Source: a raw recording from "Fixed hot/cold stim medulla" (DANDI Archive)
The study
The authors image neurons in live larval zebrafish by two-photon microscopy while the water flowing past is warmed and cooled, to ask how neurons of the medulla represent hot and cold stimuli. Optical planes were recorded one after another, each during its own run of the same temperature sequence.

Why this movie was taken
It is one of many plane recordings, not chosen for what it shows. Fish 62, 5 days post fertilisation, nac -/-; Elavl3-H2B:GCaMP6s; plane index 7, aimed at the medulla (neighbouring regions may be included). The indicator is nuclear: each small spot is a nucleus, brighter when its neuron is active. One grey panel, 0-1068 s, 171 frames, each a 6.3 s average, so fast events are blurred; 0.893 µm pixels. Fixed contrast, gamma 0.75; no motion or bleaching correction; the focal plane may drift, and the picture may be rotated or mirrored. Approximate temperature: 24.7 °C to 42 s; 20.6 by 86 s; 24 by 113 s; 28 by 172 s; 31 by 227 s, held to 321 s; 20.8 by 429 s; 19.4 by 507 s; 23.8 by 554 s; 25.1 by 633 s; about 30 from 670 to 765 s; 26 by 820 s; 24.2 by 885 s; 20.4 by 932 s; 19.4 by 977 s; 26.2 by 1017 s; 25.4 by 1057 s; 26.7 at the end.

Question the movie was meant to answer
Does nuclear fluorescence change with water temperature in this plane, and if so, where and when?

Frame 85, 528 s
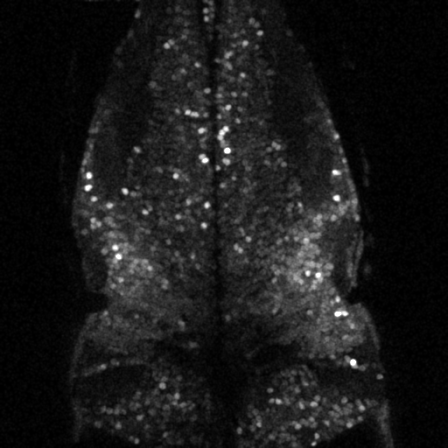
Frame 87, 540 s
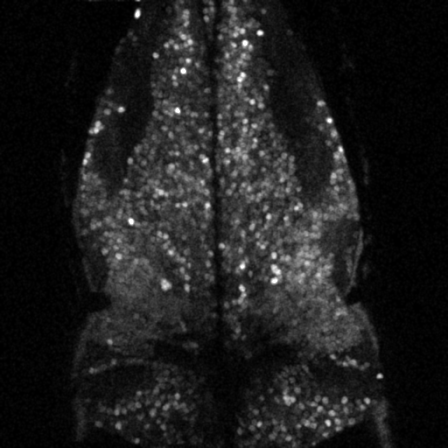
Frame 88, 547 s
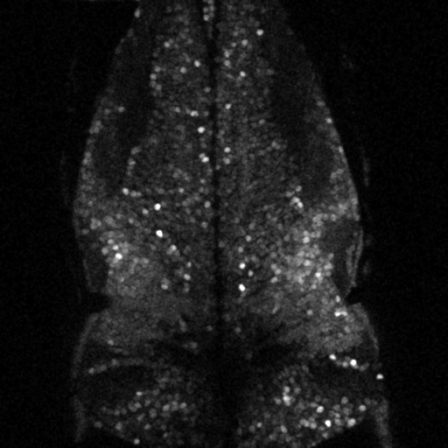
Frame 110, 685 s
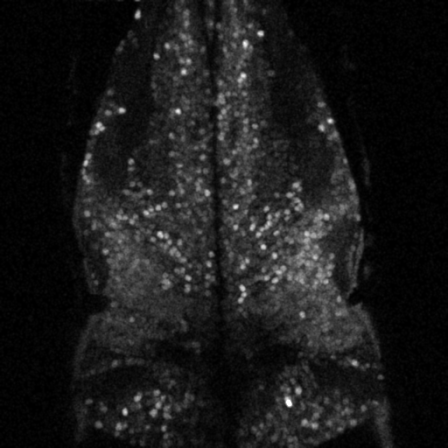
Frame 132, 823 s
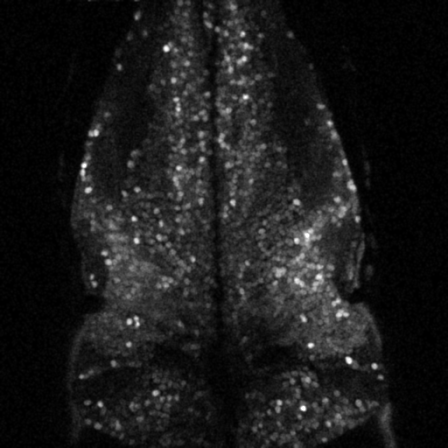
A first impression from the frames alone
Midline medullary groups hold their activity through cold while neighbouring cells fade, in two cold phases. Seen: the same nuclei, in the same arrangement, are bright at 452, 484 and 515 s, still bright at 528 s after columns and lateral margins have dimmed, and again at 942, 974 and partly 999 s. They are weaker but present at 88 s. In the steady stretch to 986 s, oblique-row and rostral-wing cells decline in the same plane, so depth cannot explain the split. Inference: these may be tonic cold-level or integrating neurons, distinct from phasic cooling cells. Their near-mirror pairing suggests a defined bilateral cell type.

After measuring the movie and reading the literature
Some midline hindbrain cells outlast neighbours in cold
In one larval zebrafish, 6 of 10 cold-active hindbrain nuclei in a small midline patch stayed bright into early re-warming in both long cold phases, against 11 of 75 column cells around them, but similar cells occur elsewhere in the plane and in every other movie checked.

First, what could not be settled. No depth stack, raw unclipped data, tail record or atlas position was available, so the cell type and the cause are untested. The midline group was not clearly found in any of five other movies.

Seen. A few nuclei on both sides of the medullary midline brighten in both long cold phases, in the same arrangement. Six of ten cold-active spots in that patch keep more than 60% of their signal into early re-warming in both phases, against 11 of 75 column cells and 19 of 133 cold-active cells elsewhere. The difference from column cells is significant (p=0.004 in each phase), but the patch was chosen in advance of the test from the claim itself; a scan blind to place gave only p=0.04. The claim's wording needs one change: wing cells fade during the hold (late/early 0.45), but columns mostly do not (1.21); they drop when warming starts.

What the signal follows. Cold level, fitted before 700 s, predicts later fluorescence well for the brightest left nucleus (R2 0.91) and brightest right one (0.85-0.91). Cooling rate does not (0.21, 0.08), and slow integration does worse. The 'tonic level' half of the reading is supported for these two cells; the 'integrating' half is not.

Could the recording have made it? The display clips three nuclei, but an unclipped ring keeps the plateau. Averaging over 6.3 s cannot make the 12-30 s differences of phase two, though in phase three the gap from column cells is one frame. Focus is the serious rival because it moves with temperature. An index measured away from all detected nuclei still predicts 0.47-0.58 of held-out variance in the six persistent spots; level does better in five of them, and focus does better for one chain cell (0.54 against 0.35). At matched focus, cold frames are brighter than neutral ones in 17-19 of 19 comparisons, from only 7 distinct cold frames; column cells pass too, so this shows a cold response, not the hold.

A special type? Evidence is against. Seventy-one of 582 nuclei here fit cold level, not clearly more at the midline (16/89 against 55/493, p=0.08); 24-70 do so in each of the five other movies. In plane 9 midline cells persist, but so do their neighbours.

Literature. The record names no paper. PMC10310322, opened in part, already describes cold-excited, absolute-temperature neurons in the larval hind- and midbrain. What is left as new is a local arrangement in one plane of one fish.

Inference. These are probably ordinary cold-level neurons, conspicuous because two are very bright beside cells that shut off as warming starts.

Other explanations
1) Temperature-linked focus drift. FOR: a focus index rises and falls with the group; near the group it predicted held-out data better than level for Rc2, Rc3 and L2; the cleaner index still gives 0.47-0.58 for the six persistent spots. Focus-matched cold frames are only about half as bright as full-cold frames (0.36-0.39 against 0.67 and 0.65). AGAINST: at matched focus, cold exceeded neutral in 18 of 19 frames for the bright nucleus, L3 and Rc2 and 17 of 19 for Rc3; but the frames are consecutive, only 7 distinct cold frames serve, and column cells pass too (19 of 19), so this shows a cold response, not the special hold. Neighbours fade while focus is still high. About 15% as main cause for L3 and the bright nucleus, about 35% as a large contributor for the chain.
2) Slow integration. FOR: growth during the hold and about 2 °C lag. AGAINST: longer time constants predict worse for every group cell; 3 of 582 nuclei prefer it. About 10%.
3) Display clipping, frame averaging and slow nuclear indicator. Clipping flattens the tops of three nuclei; an unclipped ring keeps the plateau (bright nucleus 0.64-0.71 at 474-518 s, 0.63 at 530 s, 0.25 at 562 s), though a ring can collect light from touching nuclei. The 6.3 s average is short beside the 12-30 s differences in phase two but not beside the 6 s difference in phase three. About 5%.
4) Movement or arousal: chain and column cells also brighten at about 13 s, 101-119 s and in warm water; no tail record, not testable.

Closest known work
PMC10310322 (opened, passages only): thermoregulatory circuits in larval zebrafish by MINE. SAME: two-photon nuclear GCaMP6s; a class (cluster 12) that follows absolute temperature and is excited by colder temperature, mainly in hind- and midbrain, beside rate-responsive classes. DIFFERS: random laser heat stimuli, not minute-long cold holds. LEFT AS NEW: at most that, in one plane, some such cells form a paired midline patch that outlasts most column neighbours into re-warming. Haesemeyer 2018 (rate) and 2019 (integration) are known only as cited there, not opened. PMC8996001 (abstract only): hypothermia as anaesthetic; a different question.

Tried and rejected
Plane 9, same fish: midline cells (224,139) [0.75, 0.92], (196,150) [0.79, 0.82], (199,167) [0.84, 0.87] persist, but its column median is 0.72 and 0.65, so the contrast with neighbours does not repeat. Midline enrichment of level cells: p=0.08 main, 0.57 plane 9, 0.61 plane 13, 0.001 plane 0, 0.55 fish 94, 0.014 fish 85: inconsistent. Skin patches as depth ruler: weakly sensitive. Adding focus to level did not improve held-out fit for L3 (0.91 both ways) and hardly for the bright nucleus (0.85 to 0.87). Last two searches refused. Cannot be run here: z-stack depth registration, raw unclipped frames, tail movement, atlas or transmitter identity, different cooling rates.

